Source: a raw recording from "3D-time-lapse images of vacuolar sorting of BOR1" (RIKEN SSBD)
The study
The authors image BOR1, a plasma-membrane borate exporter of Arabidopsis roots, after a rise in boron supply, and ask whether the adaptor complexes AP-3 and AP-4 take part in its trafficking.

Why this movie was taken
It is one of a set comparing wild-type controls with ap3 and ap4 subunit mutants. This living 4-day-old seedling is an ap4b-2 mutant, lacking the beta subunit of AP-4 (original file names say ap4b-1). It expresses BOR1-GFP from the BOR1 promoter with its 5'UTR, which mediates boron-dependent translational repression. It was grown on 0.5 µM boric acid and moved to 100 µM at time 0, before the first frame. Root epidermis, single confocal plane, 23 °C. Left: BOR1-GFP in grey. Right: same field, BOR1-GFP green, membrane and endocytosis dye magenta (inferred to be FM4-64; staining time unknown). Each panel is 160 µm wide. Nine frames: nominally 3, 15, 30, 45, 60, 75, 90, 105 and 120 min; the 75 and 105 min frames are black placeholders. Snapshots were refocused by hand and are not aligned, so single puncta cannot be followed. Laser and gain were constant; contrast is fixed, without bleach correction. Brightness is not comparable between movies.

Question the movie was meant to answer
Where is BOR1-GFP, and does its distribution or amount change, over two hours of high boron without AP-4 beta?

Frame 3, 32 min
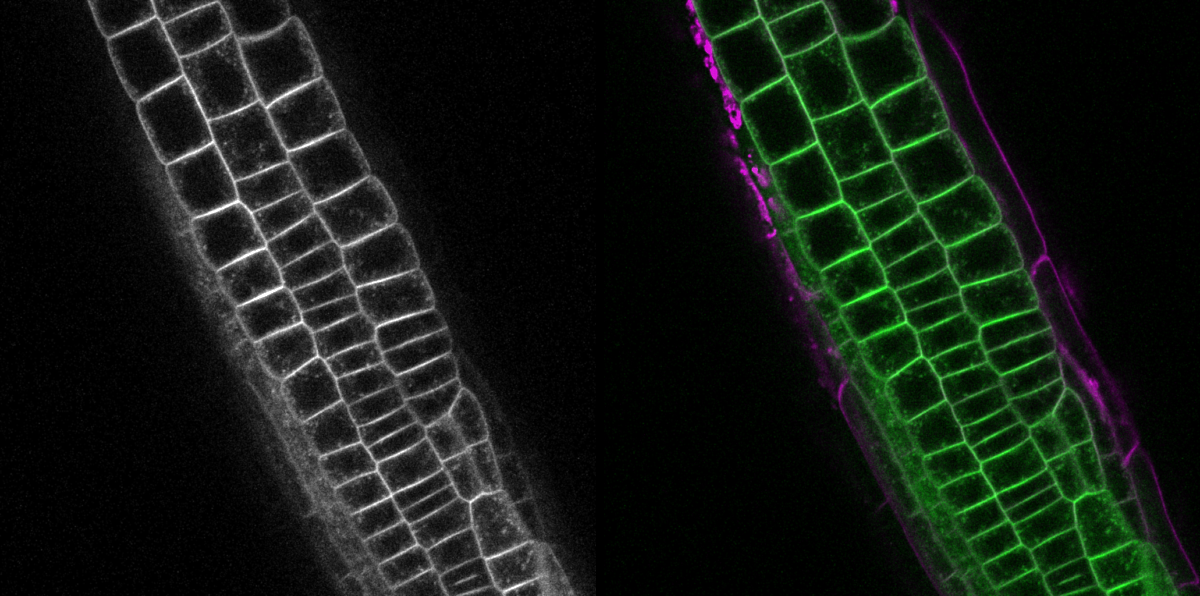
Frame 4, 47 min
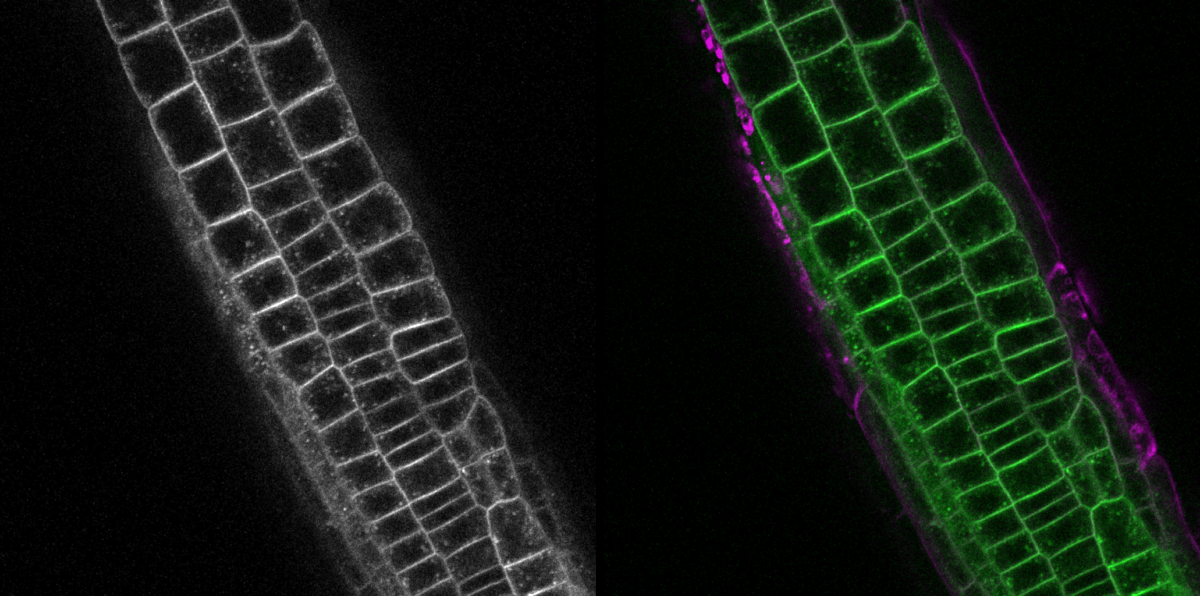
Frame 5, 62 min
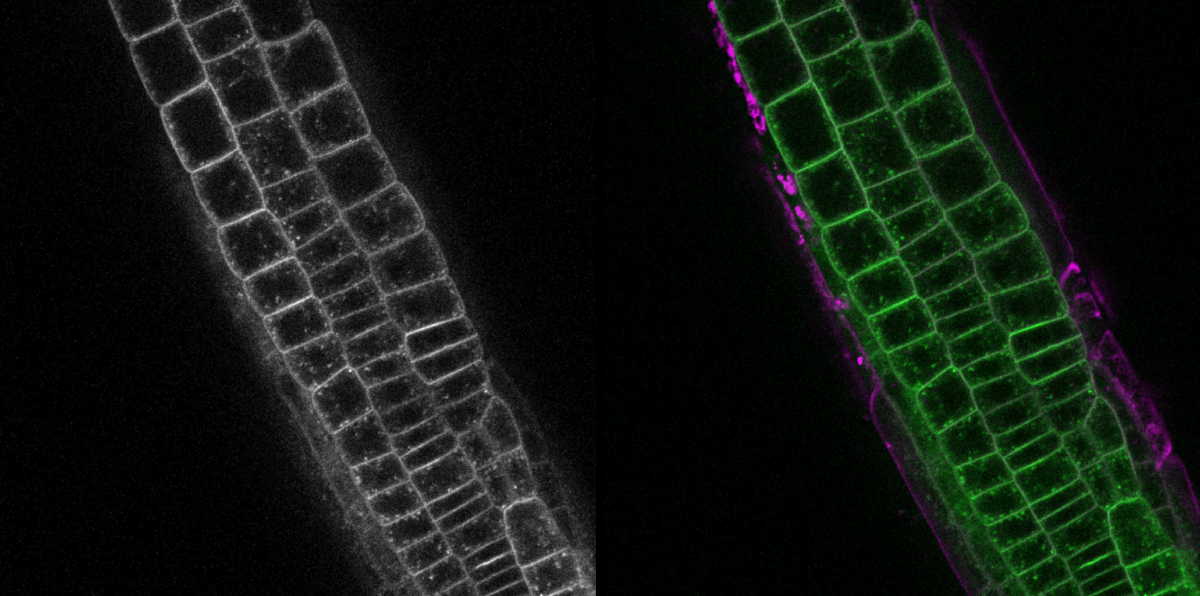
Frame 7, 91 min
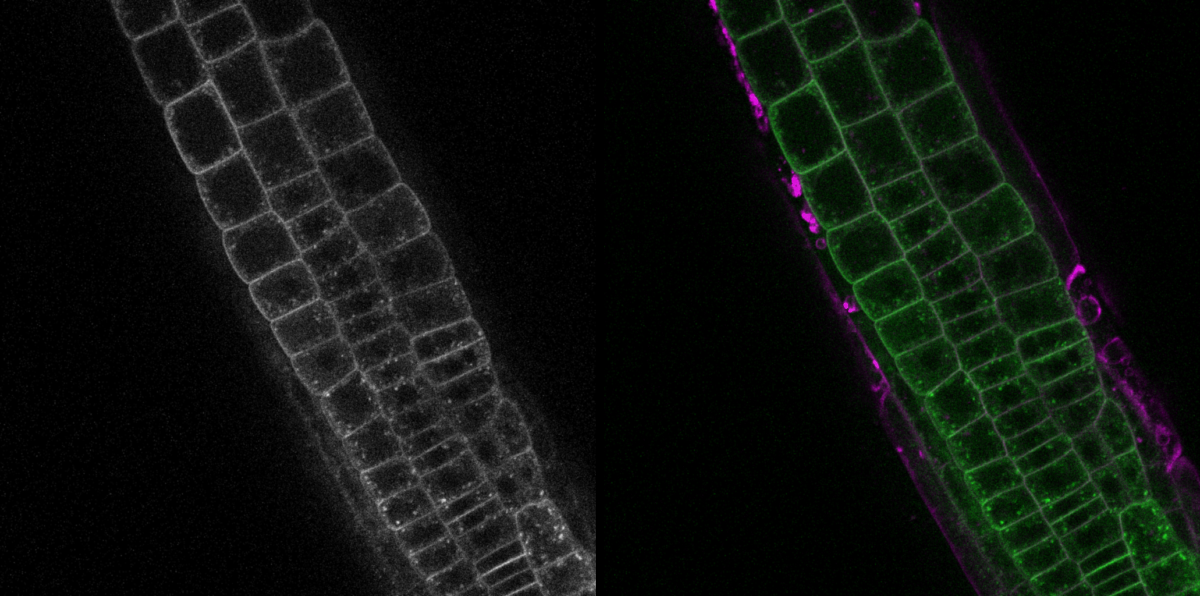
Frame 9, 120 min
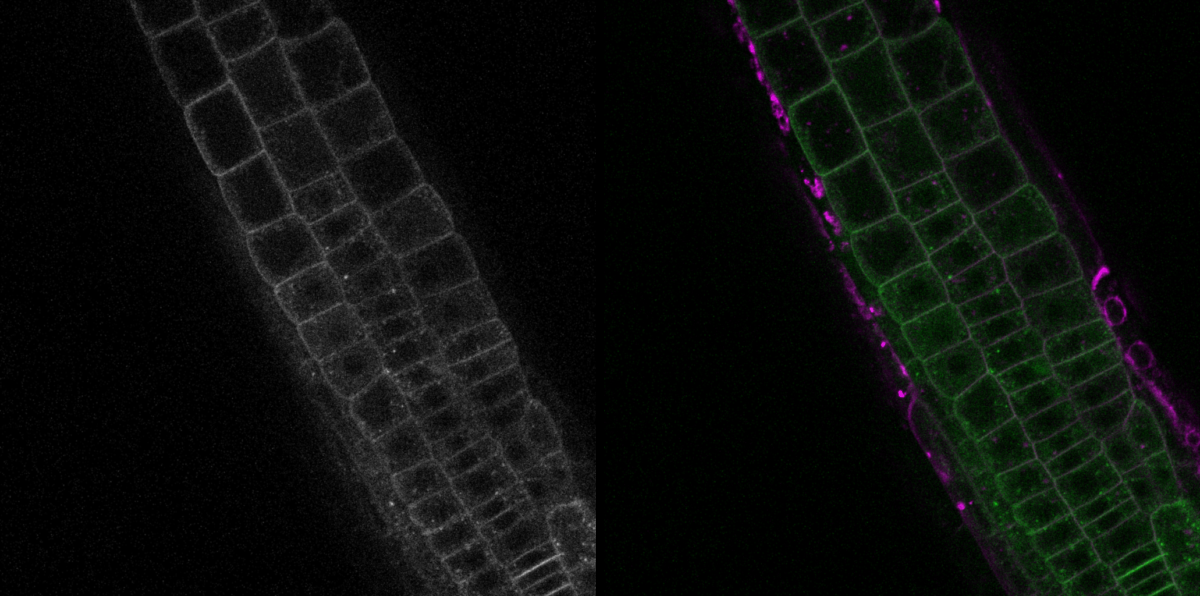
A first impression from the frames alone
Cell plates built during high boron keep BOR1 that the adjacent older wall has lost. Seen: both plates form well after the boron shift and are the brightest transverse walls near the tip at 120 min. The older wall between them is less than half as bright, without a comparable dye deficit. Established: cell plates receive secreted and recycled membrane cargo. Inference: under conditions that clear BOR1 elsewhere, young walls either receive a continuing supply or are protected from retrieval. The supply could be new synthesis, since 100 µM may not fully engage the 5'UTR brake, or endocytosed BOR1 redirected to the plate. A young wall is thus an exception to boron-induced clearance.

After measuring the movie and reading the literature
Some newly built walls stay rich in BOR1
In two Arabidopsis roots lacking part of the AP-4 sorting complex, 5 of 6 walls seen being built around the time of a boron increase ended up holding clearly more of the boron exporter BOR1 than the older walls measured beside them two hours later; the one such wall followed in a normal root did not clearly do so.

What could not be tested comes first. No movie here labels old and new BOR1, blocks synthesis or ubiquitination, shows an unregulated membrane protein, gives a z-stack, or follows plates without added boron. So cause and mechanism are open, and the one wild-type plate does not clearly repeat the effect.

The observation itself holds. In ap4b-2, a floating plate is seen at 32 min (P1) and another, incomplete, at 62 min (P2), each in a cell that was undivided one frame earlier. At 120 min P2 is 298 and P1 220; the older wall between them is 88, and eleven other older walls average 56 (maximum 92). Membrane dye is equal on new and neighbouring old walls (83-91), which argues against tilt or focus. Images are single planes with no projection or averaging; gamma was undone and late frames are unsaturated.

Counting every plate seen forming and followable to 91-120 min, 5 of 7 end clearly brighter than each flanking wall measured: 3 of 3 in ap4b-2, 2 of 3 in ap4m-3, 0 of 1 in wild type. Two other movies have no plate that can be followed late. Claims should therefore stay with the two mutant roots; dependence on AP-4 is neither shown nor excluded.

Several measurements limit the reading. The older wall B was already faint at 18 min and kept about half its signal. P2 keeps 61% from 62 to 120 min and B 57%, so P2 is bright because it began bright. Others behave differently: P0 began at about half its neighbours and ended under twofold brighter; P1 stayed flat, at the frame edge; Q3 rose from 162 to 269 while its flanks fell; Q1 fell at a rate between its two flanks. In ap4m-3 some daughter cells are brighter all round and plates are dye-poor, so the tilt control fails there. In ap4m-4 a plate is bright at 3 min, before clearance matters, so plates can be bright without any exception to clearance.

The best account (about 70%) is that cytokinesis keeps sending BOR1 to the plate while older walls clear it, with continued supply or slower removal in some walls. PMC3979144 is the nearest paper opened: endocytosed and new proteins are both routed to the division plane. PMC8136889 states that translational repression needs more boron than degradation, so new synthesis is a possible source; recycled protein is another. What is left as new is the comparison of young and old walls during BOR1 clearance, in a handful of walls. The source paper was not found; its record does not mention this. The practical lesson is to score recently divided cells separately when measuring BOR1 loss.

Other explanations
1. Young walls protected from retrieval. For: P1 flat; Q3 rises while its flanks fall to 65% and 36%; P0 keeps 32% against 13% and 21%. Against: P2 61% against B 57%; Q1 44% lies between its flanks, 33% and 50%. A rise needs added signal, so protection alone does not explain Q3. About 35% as a contributor; untested.
2. Continued supply, new or recycled. For: Q3 rises; PMC8136889 says translational repression needs higher boron than degradation does. Against: Q3's rise could include plate completion or focus; no old/new protein label. About 50% as a contributor; the two sources cannot be separated.
3. Recently divided cells retain BOR1 as a whole. For: Q1 daughters and the pair around Q2 are brighter all round in ap4m-3; the wild-type plate's lower wall is as bright as the plate. Against: in ap4b-2, T and B bound the same daughters and are far dimmer than P1 and P2. About 20% as the main cause.
4. Tilt, focus or thickness. Against: equal dye and similar GFP widths at 120 min in ap4b-2. This control is not available in ap4m-3 or wild type, where the plates are dye-poor. Under 5% in ap4b-2; about 10% elsewhere.
5. Display, projection or averaging. Single plane, no projection or time averaging; fixed contrast, gamma undone, no late saturation. Light smoothing and shrinking cannot give a two- to threefold difference between walls a few µm apart. Refocusing affects time courses more than same-frame ratios. Under 3%.
6. AP-4-specific effect. The one wild-type plate is inconclusive, so this is open, neither supported nor excluded; about 15%.

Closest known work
Nearest: PMC3979144 (opened with word search): endocytosed (PEN1, PIN1) and newly made proteins are routed to the division plane through BIG1-4. Same: plasma-membrane cargo on plates in Arabidopsis. Differs: BOR1 is used there for vacuolar delivery in the passages read; new and old walls are not compared during boron-induced clearance. Left as new: that comparison, in few walls.
PMC8136889 (opened with word search): BOR1-GFP, same 0.5 to 100 µM shift; signal falls over 120 min, K590R stays. Differs: no match for cell plate, cytokinesis or dividing.
PMC3954168 (opened with word search): in BY-2 cells, walls of two division ages both have about 5 times the BOR1-GFP of free faces. Differs: no age difference, and walls formed before the borate rise.
PMC4737877 and PMC3667747: opened with word search, no cell-plate passage. PMC3979141, PMC10355833, PMC9950755: abstracts only.

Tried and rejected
First set of old-wall lines in frame 9 missed several walls (a check overlay) and was redrawn. Dye normalisation rejected for ap4m-3 and wild type. Wild-type frame 9 not used for the witnessed plate because wall identity was ambiguous. The wild-type wall of unseen birth is not counted. My earlier statement that P2-like heavy loading explains the effect in general is withdrawn: Q3 and P0 do not fit. Tests that could not be run: photoconversion, cycloheximide, K590 mutant, an unregulated membrane protein, z-stacks, a low-boron time series; no tool calls remained.

